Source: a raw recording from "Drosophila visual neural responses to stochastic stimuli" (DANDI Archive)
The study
The authors altered ion channel expression in single cell types of the fly motion-detection circuit and asked how the timing of excitatory and inhibitory inputs relates to the speed tuning of the direction-selective T4 (light edge) and T5 (dark edge) cells.

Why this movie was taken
It is one of many recordings made to measure activity of individual cell types, with or without a manipulation, during visual stimulation. It shows the optic lobe of a living female Drosophila by two-photon microscopy (930 nm excitation). Mi1 neurons, excitatory medulla inputs to T4, express the calcium indicator GCaMP6f (brighter when calcium rises) and the bacterial sodium channel NaChBac. Other files include controls without NaChBac. One grey fluorescence panel; scale not recorded; orientation may be rotated or mirrored. The clip is an excerpt (raw frames 7603-8382 of 11577), 0 to 59.69 s, 195 frames, each an average of 4 raw frames (about 0.31 s, assuming 13 Hz; the series header says 3 Hz), so faster changes are blurred. Frames appear already motion-corrected, so black margins or jumps can occur; 1 px smoothing, fixed contrast, enlarged 2x. Stimuli were used in the session, but their content and timing in this clip are not stored. Horizontal stripes or uniform flicker are probably stray stimulus light.

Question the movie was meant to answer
How does calcium fluorescence in NaChBac-expressing Mi1 neurons behave over time and across the field during a visual-stimulus session?

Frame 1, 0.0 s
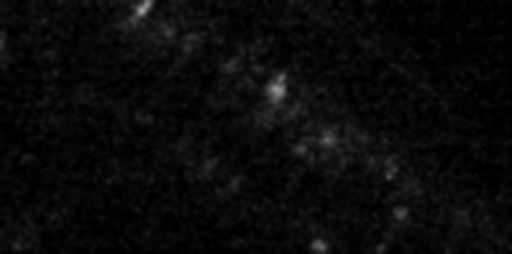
Mi1 neurons, one per column of the fly's medulla, appear mostly at low calcium here, with a few brighter exceptions. From other work, each Mi1 sends a neurite through the medulla and arborizes mainly in layers M1, M5 and M9-10. Light increments reduce glutamate release from L1, relieving inhibition of Mi1; the depolarized Mi1 then releases acetylcholine onto T4 dendrites in M10, giving T4 part of its excitatory drive.

These Mi1 cells also carry NaChBac, a voltage-gated sodium channel that opens with depolarization and inactivates slowly. It could turn normally graded responses into larger, longer or even self-sustaining depolarizations, and calcium entering through the cells' own channels would brighten GCaMP6f. The experiment asks how this changes Mi1 timing, and hence T4 speed tuning.

Faint patches form an oblique band, probably Mi1 arbors repeated column by column within one medulla layer, with weaker patches beside it that may belong to another layer. One compact patch with a short process, probably a terminal and its neurite, and an elongated profile cut off by the field edge are brightest. A single frame cannot tell whether they hold more calcium, express more indicator or simply lie better in focus.

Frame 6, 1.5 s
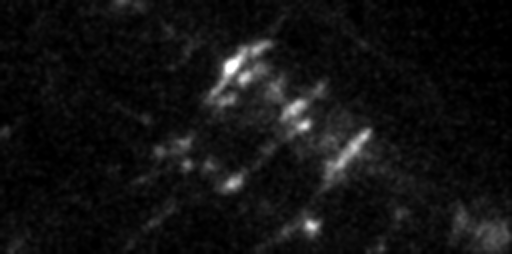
Mi1 neurons in a group of neighbouring columns switch from low to high calcium, probably because they were depolarized by a light increment, though a NaChBac-driven spontaneous event is also possible. First the earlier active cells recover: the two brightest profiles fade in place by 0.9 s, so their brightness was mostly elevated calcium, not just expression or focus. One arbor in the second layer is faintly brighter at 0.9 s. By 1.2 s it is bright, along with several arbors in the main band.

By 1.5 s further columns have joined along the band, including a long neurite, while that early arbor is already dimming. Staggered recruitment fits a stimulus crossing the retinotopic map, but columns with different delays would look similar.

The active neurites run across the band, and one appears to link arbors in both rows, supporting two layers innervated by the same cells. NaChBac could steepen such onsets by amplifying depolarization, but without a control this remains a guess.

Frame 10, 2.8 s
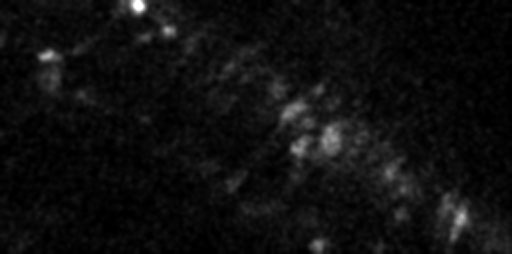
The active set of Mi1 columns is turning over: calcium falls in the cells that led at 1.5 s while neighbours along the band take over. The cluster with the brightest neurite fades to near baseline by 2.5 s. Two adjacent arbors peak at 1.8 s, one dropping quickly and the other declining over about a second. Beyond them, arbors brighten more weakly at 2.2-2.5 s, and one still further along is clearest at 2.8 s. This broad drift could reflect a moving stimulus, although the long neurite among the later arbors was already active at 1.5 s, so the order is imperfect.

The second-layer swelling that led at 1.2 s falls together with the small central arbor that rose with it. Second-layer signal therefore probably dims first because it belongs to the cells that responded first, while the main-band arbors still bright belong to later ones.

At 2.8 s, a terminal at the opposite end and a distant second-layer swelling light up abruptly, joined by a neurite, so they are probably one Mi1 starting a new depolarization. These NaChBac-expressing cells do recover, probably through channel inactivation, repolarization and calcium extrusion, with GCaMP6f unbinding lengthening the apparent decay.

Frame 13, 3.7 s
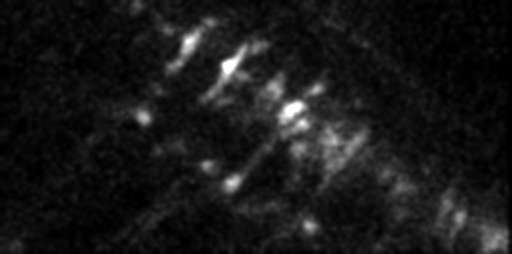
Mi1 columns respond again in a second, broader wave. It opens at the end of the band activated at 2.8 s, where the brightest terminal declines through 3.1 s as its neighbour peaks while calcium in most of the main band is low. By 3.4 s, however, cells along much of the band rise together: the long profile nearest that end, the beads and small arbors of the centre, a long neurite beyond it and several second-layer swellings. At 3.7 s a neighbouring crossing profile, the large central arbor and columns toward the far end join them, giving the highest overall calcium so far. Recruiting most of the band within about 0.6 s fits shared ON drive reaching columns with slightly different delays better than a front travelling along the retinotopic map.

The second-layer swelling joined by a faint neurite to the centre rises at 3.4 s with the small central arbor, one frame before the large arbor surges. It and the small arbor are therefore probably one Mi1, whose neurite passes close to the large arbor of another. Central arbors reactivate within about two seconds, so any NaChBac inactivation did not prevent another response.

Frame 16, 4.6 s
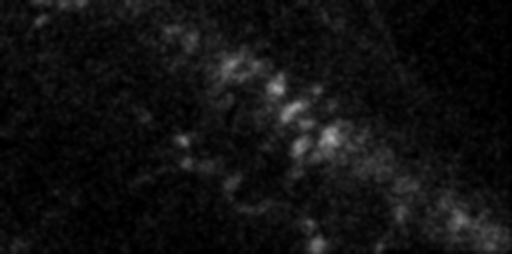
Mi1 calcium falls in most of the recruited columns, as expected once a brief shared drive is withdrawn; the wave had reached the far end of the band as well as the centre. The long profile near the starting end fades mostly by 4.3 s, its neighbour by 4.6 s, and the large central arbor somewhat more slowly. A pair of arbors just beyond the centre declines later still, staying near its peak through 4.3 s, so cells differ in how long calcium remains high. Others start afresh at 4.3 s: the uppermost central arbor, one near the far end, and two second-layer swellings on one thin neurite. Those two brighten together and are probably one Mi1.

The second-layer swelling linked to the centre dims by 4.0 s, and the small central arbor falls with it while the large arbor stays bright. This fits two neighbouring Mi1 cells better than different calcium clearance within one.

Despite NaChBac, most activated columns lose much of their calcium within about a second, probably because the cells repolarize and extrude it. The dimming arbors stay recognizable in place, so the decline mainly reflects calcium.

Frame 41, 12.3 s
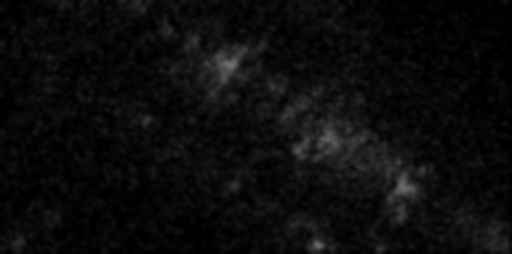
Mi1 neurons switch between a widely shared high-calcium state and near-baseline, which fits many columns receiving a common ON drive that comes and goes. From 5.2 to about 7.7 s the central columns respond repeatedly, each new rise following a partial fall. Calcium then drops across the band, and from about 8.9 to 10.2 s it is nearly silent, resembling the quiet at the start of the clip. One exception is a row of three neighbouring beads and a second-layer swelling, which brighten together at 9.2-9.5 s and are probably varicosities of a single Mi1. At 10.5 s central columns and their linked second-layer swelling return abruptly; by 11.1 s the beads and an adjacent crossing profile join them. By 12.3 s most have dimmed, leaving diffuse residual signal.

A few swellings that never respond keep their brightness through the silence, and the same central arbors reappear in place afterwards, so calcium falls rather than focus being lost.

NaChBac may enlarge these surges, but it does not lock the cells on: even strong responses mostly fade within about a second, probably by repolarization and calcium extrusion.

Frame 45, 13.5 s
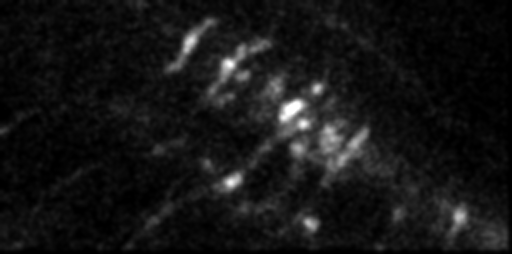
Mi1 activity goes from one column to a near-synchronous surge across many, as expected if a broad ON drive reaches cells with different delays or thresholds. One main-band arbor and a second-layer swelling lead at 12.6 s; that arbor strengthens at 12.9 s, then fades. At 13.2 s columns along most of the band light up, including profiles at one end and the centre, and several intensify by 13.5 s. Diffuse signal at the far end stays raised meanwhile, as would be seen if many overlapping arbors responded there.

A neurite runs from the centre to a bright second-layer swelling and continues beyond it. The swelling and the small central arbor both rise at 13.2 s, while the large arbor beside them jumps only at 13.5 s. The swelling and small arbor therefore probably belong to one Mi1 spanning both layers, and the large arbor to its neighbour.

The leading pair behaves differently, its swelling fading about one frame before the arbor; that could be unequal calcium handling in one cell or two cells answering nearly together. NaChBac may sharpen the recruitment, but without a matched response from a control this cannot be tested here.

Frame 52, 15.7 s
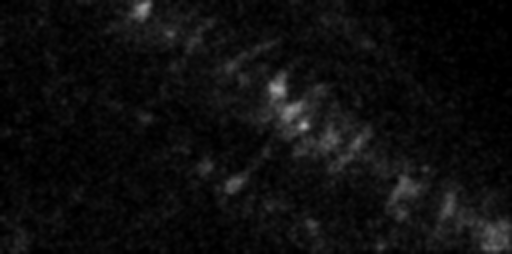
Mi1 neurons across the band stay active through a second brightening, then lose calcium together by 15.7 s, as expected if a shared ON drive rises twice and wanes. At 13.8-14.2 s activity shifts to one crossing profile and two other second-layer swellings, one of them joined to the terminal at the band's end. The large central arbor dims by half at 14.2 s, rises again at 14.8-15.1 s and fades over the next 0.6 s. NaChBac therefore neither locks this cell on nor leaves it long refractory.

The linked second-layer swelling and the small central arbor beside the large one also respond twice, but on their own schedule: both fall after 13.5 s, reach a low at 14.2-14.5 s and peak at 15.1 s, a frame after the large arbor begins to rise. The neurite runs toward the small arbor. This timing strengthens the view that they are one Mi1, with the large arbor belonging to a neighbour that receives similar but not identical drive.

The arbors dim and recover without changing place, so the dip and the final decline both reflect calcium.

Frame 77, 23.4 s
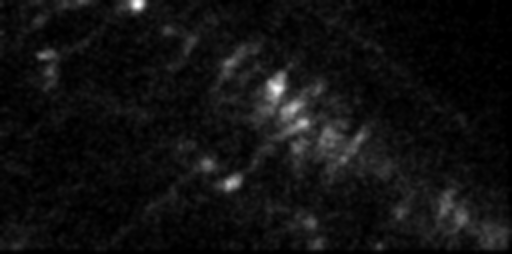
Mi1 columns keep responding until about 17.8 s, fall nearly silent and then resume, with neighbours taking turns as well as rising together. The central group, its linked second-layer swelling and two other swellings are active at 16.9 s, mostly quiet from 18.5 to 20.0 s and active again at 20.3-20.9 s. This third lull comes about ten seconds after the second, which came about nine after the first, so a repeating cycle of drive and rest is probable. The pause is not complete: a crossing profile, the three beads and one second-layer swelling respond at 19.1 s while the centre is silent.

After the lull, another profile becomes intensely bright at 22.2 s and is faint again by 23.4 s, so local differences persist within a widely shared rhythm. NaChBac could enlarge such a flare or trigger it spontaneously.

The linked swelling and small central arbor repeatedly rise and fall together, and at 23.4 s a neurite visibly joins them, strengthening the view that they are one Mi1. The uppermost central arbor is dim when its neighbours peak at 16.9 s and responds alone at 17.8 s, so it probably has separate input.

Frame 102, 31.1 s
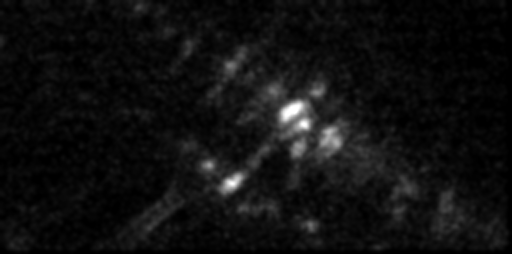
Mi1 neurons pass from repeated band-wide surges into the deepest quiet so far, as expected if shared ON drive comes in bursts and then lapses. At 23.7 s columns along most of the band and several second-layer swellings brighten together. Further surges follow at 24.6, 25.8 and 27.1 s, each with a different membership: at 25.8 s two crossing profiles toward one end flare along their whole lengths, and at 27.1 s these are dim while the three beads beside one of them are bright. The beads therefore belong to a neighbouring Mi1.

Calcium then falls everywhere, reaching its minimum at 29.2 s, again about ten seconds after the previous lull. Unresponsive swellings keep their brightness, so focus was not lost. Activity returns selectively: the uppermost central arbor and an oblique profile are bright at 29.8 s, a crossing profile follows, and the remaining central group takes over by 31.1 s.

The linked swelling and small central arbor are dim together at 25.8 s while the large arbor stays high, then both return at 27.1 s as it weakens, further supporting two cells. NaChBac may steepen these onsets, but every surge decays.

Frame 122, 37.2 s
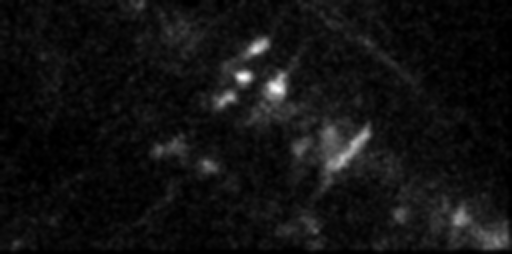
Mi1 neurons keep trading activity as individual cells, with broader surges between. The three beads and their second-layer swelling light up at 31.7-32.0 s as the central group weakens, then return at 35.4 and 37.2 s, always together; the crossing profile beside them follows its own schedule at 33.5 and 35.4 s. They are most simply two neighbouring Mi1 cells, since each rises abruptly and then fades in place while unresponsive swellings nearby stay equally sharp. Movement in depth would not readily give each cell that sudden rise and slower decay.

Much of the band is active at 33.5-34.5 s, dims by 35.1 s and surges again at 35.4 s, when beads, crossing profile and central arbors respond in the same frame, as shared ON drive would produce.

At 33.8 s the outer profile and a second-layer swelling beyond it flare together, but at 19.1 s that swelling responded without the profile, and at 22.2 s the profile without it, so they are probably separate cells.

The linked swelling and small central arbor rise in the same frame at 33.2 s and peak together at 33.5 s, the swelling slightly ahead, so they still behave as one Mi1. NaChBac may steepen these onsets.

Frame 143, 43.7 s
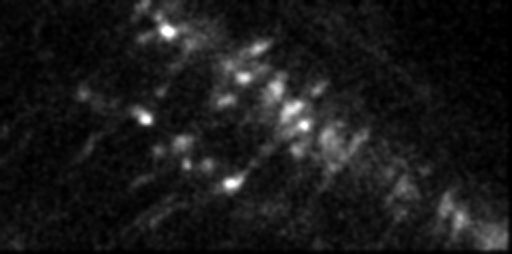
Mi1 neurons go from a long near-silence to the broadest activation so far, most simply explained by a shared ON drive arriving after a pause. After a response at 37.5-38.2 s the field quietens from about 38.5 to 41.5 s, a fifth lull spaced roughly ten seconds from the one before. A few cells still answer weakly: arbors just beyond the centre at 39.1-39.4 s and the uppermost and large central arbors at 40.0 s. At 41.8 s several columns and second-layer swellings switch on within one frame, the crossing profile flares at 42.5 s, and columns along most of the band are bright together with many second-layer swellings at 43.7 s.

The three beads and far-end arbors, which often take turns with the central group, now light up alongside it, as expected of separate cells receiving common drive.

The linked swelling and small arbor rise together at 37.5, 41.8 and 43.7 s, joined by a beaded neurite, strengthening the one-cell reading. NaChBac may amplify this recruitment, but near-silence shows the cells still repolarize. Their quiet could equally follow lost drive, inhibition or slow recovery from NaChBac inactivation.

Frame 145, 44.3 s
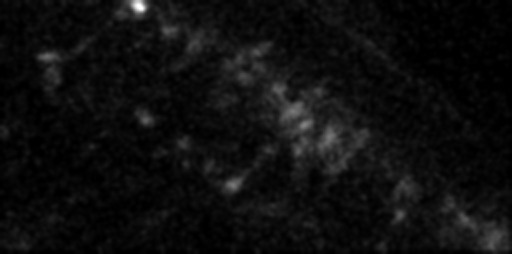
Mi1 neurons lose calcium across most of the band within about 0.6 s, as expected if the shared drive is withdrawn and the cells repolarize. Most arbors and second-layer swellings dim in place, so calcium is falling. Decay is uneven: one arbor beside the band is nearly gone by 44.0 s, while the large central arbor is still fairly bright then and dims by 44.3 s. The linked swelling and small arbor decline together, still joined by their neurite.

One column at the band's end does the opposite. Its arbor brightens sharply at 44.0 s as its immediate neighbour fades, and a distant second-layer swelling appears with it. By 44.3 s a thin neurite visibly joins the two. This pair has repeatedly lit up together before, as at 2.8 and 20.3 s, so they are probably one Mi1, now with later local drive or a NaChBac-assisted event. The rapid general decline shows that NaChBac did not hold most cells active after this broad surge.

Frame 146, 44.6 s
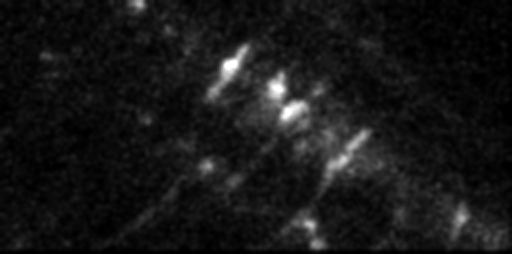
A subset of Mi1 neurons starts a fresh calcium response just as the broad surge dies away, as expected if ON drive returns to some columns or a few cells generate a NaChBac-assisted event. Within about 0.3 s the two upper central arbors brighten strongly where they were already visible, and a swollen crossing profile flares along its full length in neighbouring columns. On the other side of the centre, another profile brightens with a neurite leading toward two second-layer swellings; the nearer one probably belongs to the same Mi1, while the other may be a separate cell.

Other cells decline: the end-column arbor and its distant swelling fade together, as do the small central arbor and its linked swelling, supporting both one-cell pairings. Cells that led the previous surge are thus sitting this one out while others take part, so the two responses recruit overlapping but different sets.

The sharp profiles replace hazier patches because few overlapping cells are bright, and structures already visible brighten in place. The active cells reach near-peak fluorescence within a single frame, so their rise takes no more than about 0.3 s.

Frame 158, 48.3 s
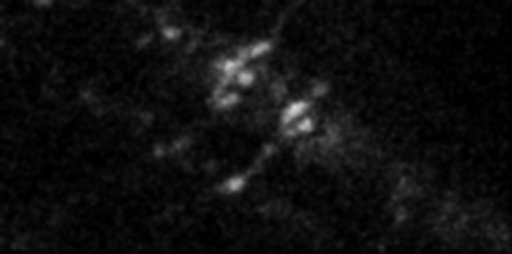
Mi1 neurons in different columns respond in quick succession, as expected when local ON drive keeps changing. By 45.2 s the crossing profile, central arbors and profile on the far side all dim while keeping their shapes, so calcium falls there within about 0.6 s. NaChBac therefore did not sustain this response.

The next exchanges follow cell by cell. At 45.5-45.8 s the three beads, the small central arbor with its linked swelling, and the slow pair beyond the centre take over. At 46.2-46.5 s the outer profile nearer the band's end flares, and activity is lower by 47.1 s. The crossing profile and large central arbor return strongly at 47.7 s, and the beads follow one frame later, so that by 48.3 s profile and beads overlap as two adjacent Mi1 cells. Overall calcium is by then declining.

The linked swelling again follows the small central arbor: both are weak at 45.2 s while the large arbor persists, and bright at 45.8 s while it is dim. At 47.7 s all three are bright, and the large arbor's own neurite probably runs alongside that of its neighbour.

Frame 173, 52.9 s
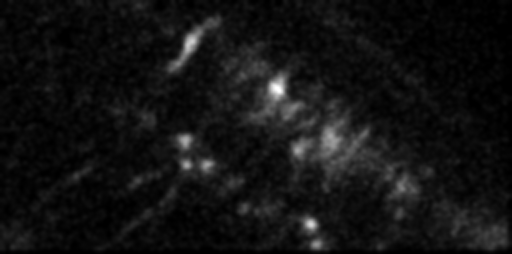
Mi1 neurons quieten almost completely by 49.2 s, about ten seconds after the previous lull began, then respond in separate columns, most simply because shared drive lapses and local drive returns. Arbors beyond the centre and an oblique profile start at 49.5-49.8 s, the uppermost central arbor at 50.2 s and the crossing profile with a distant second-layer swelling at 50.5 s. Calcium is low again at 51.1 s. The beads and the small central arbor with its linked swelling follow at 51.4-51.7 s, the large arbor at 52.0 s, and the outer profile at 52.3 s.

These are changes within cells that keep their shape: the crossing profile is nearly absent at 49.8 s, intense at 50.5 s and gone again at 52.9 s, while the uppermost arbor beside it brightens twice in place within about 2.7 s. The outer profile dims by 52.9 s without changing form. NaChBac may steepen these onsets but does not prolong them beyond a second or so.

Neurites extend past the second-layer swellings at 50.5 and 52.9 s, so some structures I called terminals are probably en-passant arbors, perhaps in M5.

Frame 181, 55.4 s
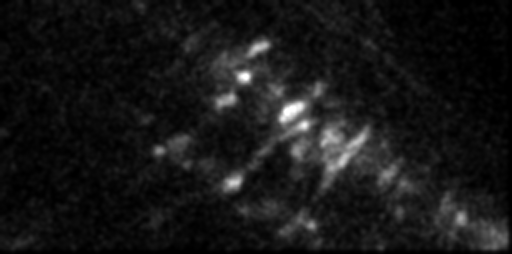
Mi1 neurons across much of the band surge together at 53.2 s, including second-layer swellings, then mostly quieten over about 1.5 s before responding again. Shared ON drive followed by repolarization would explain this; the timing, nearly ten seconds after the surge at 43.7 s, fits the recurring cycle. A crossing profile peaks at 53.5 s and keeps its shape while dimming to 54.5 s, so its calcium falls despite NaChBac.

The linked swelling and small central arbor are bright at 53.2 s, weaker at 53.8-54.2 s while the large arbor responds on its own, and bright again at 55.1 s. At 55.4 s their neurite clearly bypasses the large arbor, strengthening the one-cell reading.

Three beads appear abruptly at 55.4 s while the large arbor barely changes, so a neighbouring cell has its own calcium rise. The uppermost and large central arbors also keep separate schedules: the uppermost starts at 52.9 and 54.5 s, the large one at 53.8 and 55.1 s. They probably receive different local drive, or differ in when they are ready to respond again.

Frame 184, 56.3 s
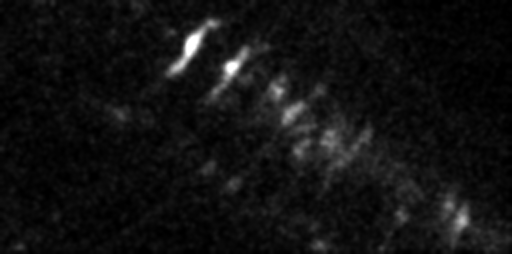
Mi1 neurons pass activity roughly column by column from the centre toward one end of the band, as expected if a light increment moves across the retinotopic map. The large central arbor is already bright at 55.4 s. The uppermost arbor joins at 55.7 s and a crossing profile follows at 56.0 s. The outermost profile, moderate then, becomes intense at 56.3 s. It brightens in place as the crossing profile begins to dim and the central arbors fade without losing shape, so calcium is really changing. NaChBac may steepen this last onset.

The order is not perfect: the beads next to the crossing profile responded at 55.4 s, before the uppermost arbor, and an arbor near the opposite end also strengthens, so one sweep does not explain everything. In earlier surges, such as that at 35.4 s, several of these neighbours started in the same frame. A fixed delay for each column is therefore a poor explanation, and changing local drive a better one.

The linked second-layer swelling and small central arbor again decline together, supporting the one-cell pairing.

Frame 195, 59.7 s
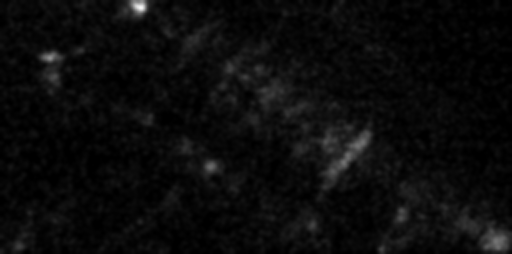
Mi1 neurons in the centre take up a fresh calcium response as the outer columns end theirs, then most of the band quietens, as expected if ON drive returns and lapses. By 56.9 s the outermost and crossing profiles dim while staying recognizable, so NaChBac did not sustain their surge. The small central arbor and its linked second-layer swelling flare together, visibly joined, and fade by 58.5 s; this is among the best evidence that they are one Mi1. Its neurite continues past the swelling, which is probably en passant.

The beads rise at 57.8 s and the crossing profile peaks at 58.2 s as the large central arbor dims. The outermost profile does not follow, so activity does not sweep outward every time. A different second-layer swelling rises and fades with them.

From 58.8 s the field is quiet again, close to ten seconds after the lull at 49.2 s, and the crossing profile dims in place. A few cells still answer: an oblique profile with a nearby second-layer swelling at 58.8-59.1 s, and at 59.7 s the end-column arbor with its distant swelling, the pair that repeatedly lit up together before. Their familiar pairing points to calcium rather than a focal shift.

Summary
Mi1 neurons carry light-increment signals through the medulla: L1 releases less glutamate, and Mi1 depolarizes and excites T4; glutamatergic and GABAergic inhibition both shape this ON response (PMC6845231). NaChBac can produce long depolarizations, but in fly Kenyon cells it lowered excitability (PMC12487611), so its effect in Mi1 cannot be assumed. Over the minute, overall Mi1 calcium rose and fell in a cycle of about 10 s (at the assumed 13 Hz), with lulls near 0.9, 10, 20, 29, 41 and 49 s and another beginning at 59 s. Within each active phase, single cells responded repeatedly, sometimes nearly together (3.4-3.7, 23.7, 35.4, 43.7, 53.2 s) and sometimes separately (22.2, 50.5, 52.3 s). One roughly ordered passage ran outward from the centre (55.4-56.3 s), but neighbours showed no consistent order. Cells typically rose within one 0.3 s frame and faded over about a second, probably by repolarization and calcium extrusion. A repeating stimulus-and-rest schedule with local variation would explain this, but the stimulus is not stored.

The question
Calcium in NaChBac-expressing Mi1 neurons is intermittent, reversible, cell-specific and grouped into slow cycles. It ranges from near-silence (29.2, 41.5 s) to activation along most of the band (43.7 s), then drops within about 0.6 s (44.3 s). The exchanges are mostly real calcium changes: separate parts of presumed single cells rise together, fade in place, and unresponsive swellings keep their brightness through the lulls. No followed cell stayed at peak throughout, though one pair of arbors beyond the centre decayed more slowly than its neighbours.

The movie therefore answers the descriptive question well, but not the cause. Averaging over 0.31 s blurs onsets, and the brightest peaks are clipped by the display. Without stimulus timing, evoked and spontaneous events cannot be securely separated. Clips from two control flies and two other NaChBac flies showed neither as regular a cycle nor as abrupt an average onset, so nothing here can be attributed to NaChBac.

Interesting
1. The small central arbor and its linked second-layer swelling rise and fall together all through the clip (correlation about 0.95; 27.1, 43.7, 56.9 s), while the large arbor beside them often does not. They are probably one Mi1 (fairly sure), and so are the three beads. Sparse labelling with fast volumetric imaging would confirm it.

2. Most followed cells show abrupt rises, slower decay and seldom a new large rise within about 1.2 s. In the unclipped slow pair, detected peaks vary by only about 7%. NaChBac could be making regenerative, all-or-none-like events in these normally graded cells (low confidence, since the other NaChBac clips lack the pattern). Voltage imaging or patch clamp at graded contrasts and in darkness, with matched controls, would test this.

3. The 10 s cycle is clear (autocorrelation about 0.65 at one, two and three cycles), and response times within it repeat weakly. A repeating stimulus is the likeliest cause (moderately sure); shared inhibition, an internal rhythm or slow recovery from NaChBac inactivation could contribute. Logged stimuli and recordings in darkness would separate these.

